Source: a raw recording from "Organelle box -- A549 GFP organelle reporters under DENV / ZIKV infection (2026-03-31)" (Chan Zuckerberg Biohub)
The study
Live A549 human lung adenocarcinoma cells, each well carrying one GFP-tagged organelle marker, are imaged in 3D every 6 h on a spinning-disk confocal, in dengue-infected, Zika-infected and two uninfected wells. The collection allows organelle reporters to be compared across these conditions.

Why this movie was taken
It is one of 9 fields from dengue well C6 with the RAB11A marker; it was not chosen for what it shows and may be uneventful. Left, in grey: GFP-RAB11A, a marker for recycling endosomes, as a maximum projection that may not span the cells' whole depth (gamma 0.7, fixed contrast; the brightest parts can saturate). Right: label-free phase, one plane, reconstructed from brightfield. Only 4 frames, at 0, 6, 12 and 18 h after the first; filming began a few hours after virus was added, exact time and dose not given. 0.352 µm per pixel, each panel about 210 µm wide. No channel reports which cells are infected. Cells can move, divide or detach unseen between frames; bleaching, drift and focus are uncorrected. Fields of one well may overlap and are not independent replicates.

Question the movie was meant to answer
Do the distribution and brightness of the RAB11A signal, and the cells' shape and number, change over 18 h in a dengue-infected well, and how does this compare with Zika-infected and uninfected wells?

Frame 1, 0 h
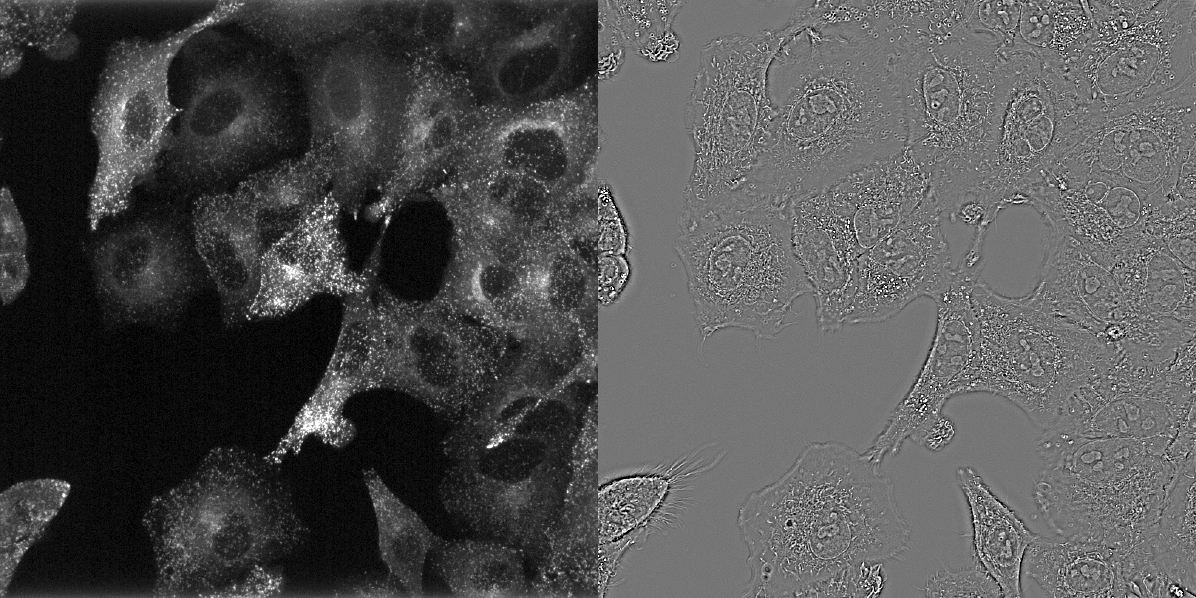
These A549 cells, an epithelial line from lung tumour, carry GFP on RAB11A, a small GTPase of recycling endosomes. Cells continually internalise membrane, receptors and integrins, and RAB11A vesicles, hauled along microtubules, return much of that cargo to the surface, often via a compartment near the centrosome. From other work, dengue enters by endocytosis, replicates on remodelled ER and leaves through the secretory route, so infection could disturb this traffic directly or through general stress.

A few hours after virus addition, the recycling system looks intact: RAB11A marks scattered puncta over a diffuse cytosolic haze, nuclei are mostly darker, and several cells concentrate signal beside the nucleus. Brightness differs greatly between neighbours, probably from uneven reporter expression and cell thickness; it cannot identify infected cells. One elongated cell packs puncta into a protrusion reaching toward a spread neighbour, with a rounded lobe on its side. That could be recycling directed to a moving edge, a retracting tail, or simply thicker cytoplasm.

Most cells are flat and adherent, with clear nuclei and nucleoli in phase, in a patchy sheet with open space to move into. A few are compact, one trailing fine fibres that suggest retraction. This is the baseline, not a pre-infection state.

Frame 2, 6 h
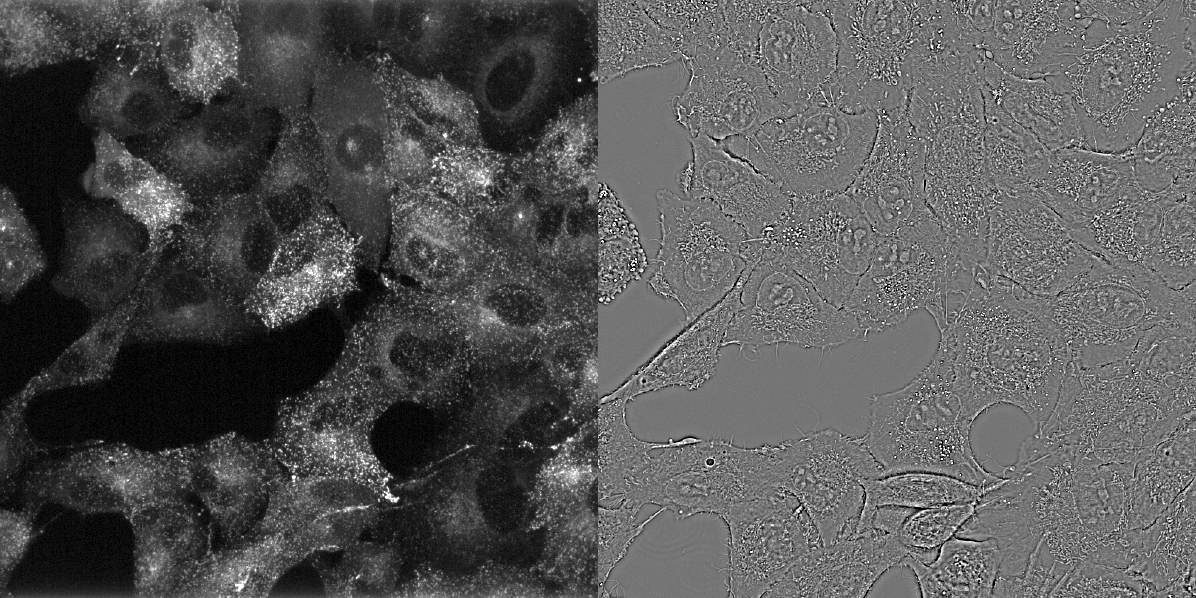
The cells spread and migrate into open space, so the sheet is more continuous. The small hole between neighbours has closed, and a band of flat cells now bounds the central gap from below. More cells occupy the field, but six unseen hours leave division and immigration unresolved.

The elongated cell appears to have advanced: a broad, spread cell with its nucleus now fills roughly where the protrusion was. If it is the same cell, that favours a leading protrusion over a retracting tail. Its RAB11A puncta have dispersed through the cytoplasm, with a cluster beside the nucleus and a bright tip at the opposite end from the central gap. Recycling vesicles may be returning integrins to support this spreading, though thinner cytoplasm would also dilute the signal.

The bright cell bordering the gap keeps dense puncta and a juxtanuclear cluster. Without widespread rounding or loss of puncta, there is no evident cytopathic effect, but infection cannot be excluded.

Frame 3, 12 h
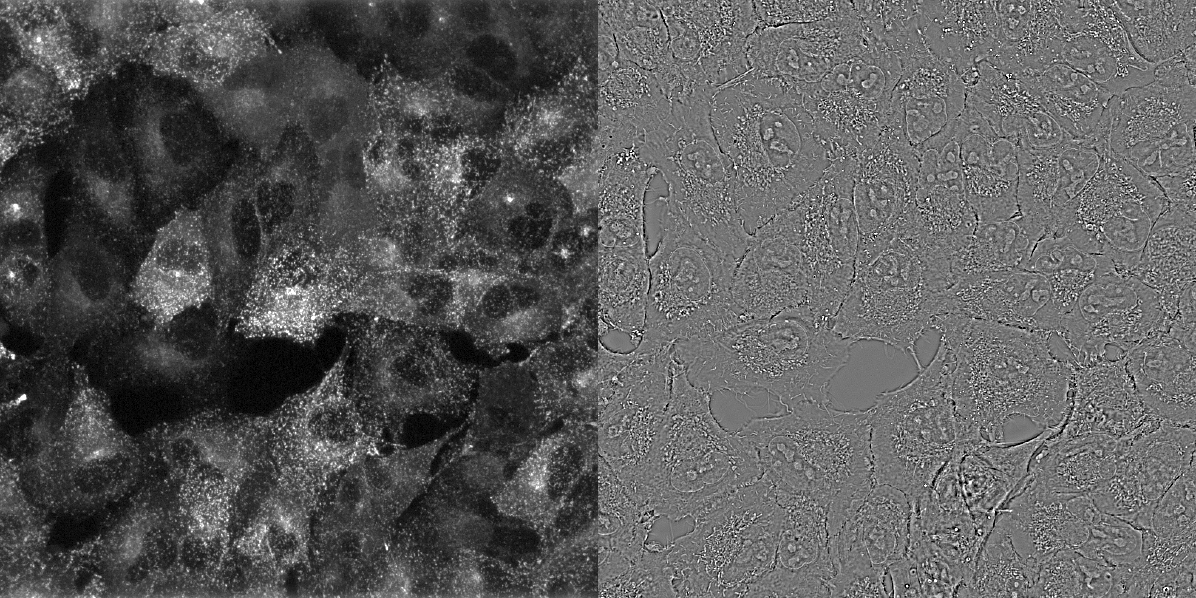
The sheet is closing over its bare substrate, which is down to about 1% of the field from 11% at 6 h: cells have filled most of the open area at the left, and the central gap has shrunk as flat cells extend into it from several sides. Phase shows thin cytoplasm where RAB11A is almost dark, so the dark area overstates the remaining gap. Spreading and migration contribute, but nuclei are also clearly more numerous, so division or immigration must add cells, although no mitosis is caught.

The bright cell from the left margin, if the same one, has moved roughly 30 µm into the sheet and become polygonal. Its puncta pack the side facing the central gap, with a focus beside the nucleus, probably a pericentrosomal recycling compartment. At the far left, what is probably the compact, joined pair seen there at 0 h, perhaps recent sisters, has flattened into two cells, each with a sharp focus; others at the right margin have them too. The bright gap-edge cell keeps its dense puncta, so recycling organisation persists.

A crowded, high-contrast knot now lies where two spindle-shaped cells were. RAB11A outlines at least two dark nuclei there, so it is probably those cells overlapping. It is not evidence of dengue cytopathic effect.

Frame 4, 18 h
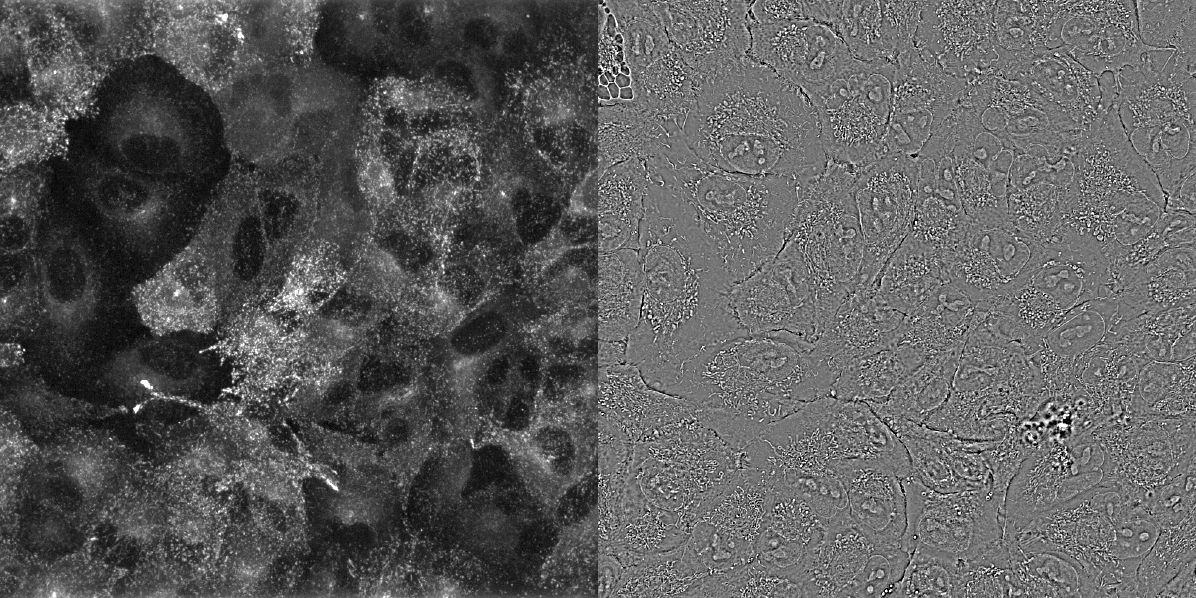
The sheet has sealed: cells now cover the central gap, and phase shows almost no bare substrate. The dim cell bordering the gap has spread across part of it, while a broad RAB11A-rich area with spiky edges has filled the rest. Phase shows several nuclei within that area, so it is probably overlapping or newly divided cells, not one broadened cell. A dense juxtanuclear patch persists in its upper part, so the bright gap-edge cell need not have dispersed its recycling compartment. Its bright neighbour keeps a compact focus beside the nucleus, as do the paired cells at the far left and a cell toward the right.

Where the fronts met, thin, RAB11A-rich processes with bright tips, probably from cells below, follow cell borders; one, about 35 µm long, runs along the dim cell. These could be protrusions supplied with recycled membrane or tails stretched as neighbours pull apart.

The crowded knot still appears as a compact pair close to its earlier place. A separate cluster of large vesicle-like bodies has appeared about 30 µm away, without matching RAB11A signal and over apparently continuous cytoplasm: probably debris from a dying cell or swollen vacuoles. At the upper-left edge, a honeycomb of compartments a few micrometres wide suggests a vacuolated cell. Infection, crowding or normal turnover could cause either; most cells remain flat and attached.

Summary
RAB11A vesicles return internalised membrane, receptors and integrins to the surface, which can supply spreading and migrating cells; in A549 cells, depleting the RAB11 effector RCP slows migration (PMC5739595). At 0 h, the cells formed a patchy sheet, with about a quarter of the field bare and RAB11A in scattered puncta and some juxtanuclear clusters. By 6 h, cells had entered the open space; one elongated cell had apparently advanced into a broad shape, its puncta dispersing. By 12 h, only about 1% was bare, and several cells held a sharp focus beside the nucleus, probably pericentrosomal. By 18 h, the sheet was continuous. A broad RAB11A-rich area, probably more than one cell, filled part of the last gap, and several cells kept foci. Nuclei roughly doubled by eye, from about 26 to somewhat over 50, so division or immigration joined migration and spreading in closing the sheet. Large vesicle-like bodies at 18 h suggest local death or vacuolation, but most cells stayed flat and attached. The cells thus kept a punctate recycling system while building a sheet, which shows compatibility, not that recycling drove closure.

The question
Partly. Here cells become more numerous and packed. RAB11A signal covers more of the field largely because cells do, but its mean over cell-covered area also rises by about a quarter and puncta density by about a fifth (0 to 18 h). This does not track infection: the same measures change by only a few per cent in another dengue field. In two uninfected fields, mean signal is nearly flat and puncta density rises by under a tenth; in two Zika fields, mean signal falls by about 8% and 16%. This field's puncta density starts low and ends near the uninfected values. Uninfected sheets also close, from 33% to under 1% bare and from 45% to 12%, and one gained many nuclei, so closure and crowding need no virus. No widespread cytopathic effect or collapse of recycling endosomes appears. Six fields from four wells, with infection unmarked and starting densities different, cannot exclude a smaller dengue effect.

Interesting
1. RAB11A concentrates in thin processes and tips, in the elongated cell at 0 h and where fronts met at 18 h; bright tips also occur in uninfected cells. It could mark cargo delivery to protrusions or retracting tails. The enrichment is clear, its role uncertain. Minute-scale imaging with an integrin and a membrane marker, then RAB11A knockdown, would test this.

2. Some cells gather RAB11A into one compact focus (clearest at 12 h, still in several at 18 h) while neighbours do not. Uninfected fields show such foci too, so infection is not required; cell-cycle stage or centrosome position could explain them. Moderately sure of the difference, unsure of the cause. Test with pericentrin and cell-cycle markers, and dengue NS3 staining to ask whether infection shifts the proportion.

3. Clusters of large vesicle-like bodies or honeycombs appear late here, in another dengue field and in both Zika fields, but no clear counterpart was found in two uninfected fields. Vacuolation is known in cells exposed to viruses and often, not always, accompanies death (PMC5342458). Low confidence, because these are few, rare events and the infected fields examined were mostly denser. Test by counting them blind in all fields with NS3, LysoTracker, ER and caspase markers.

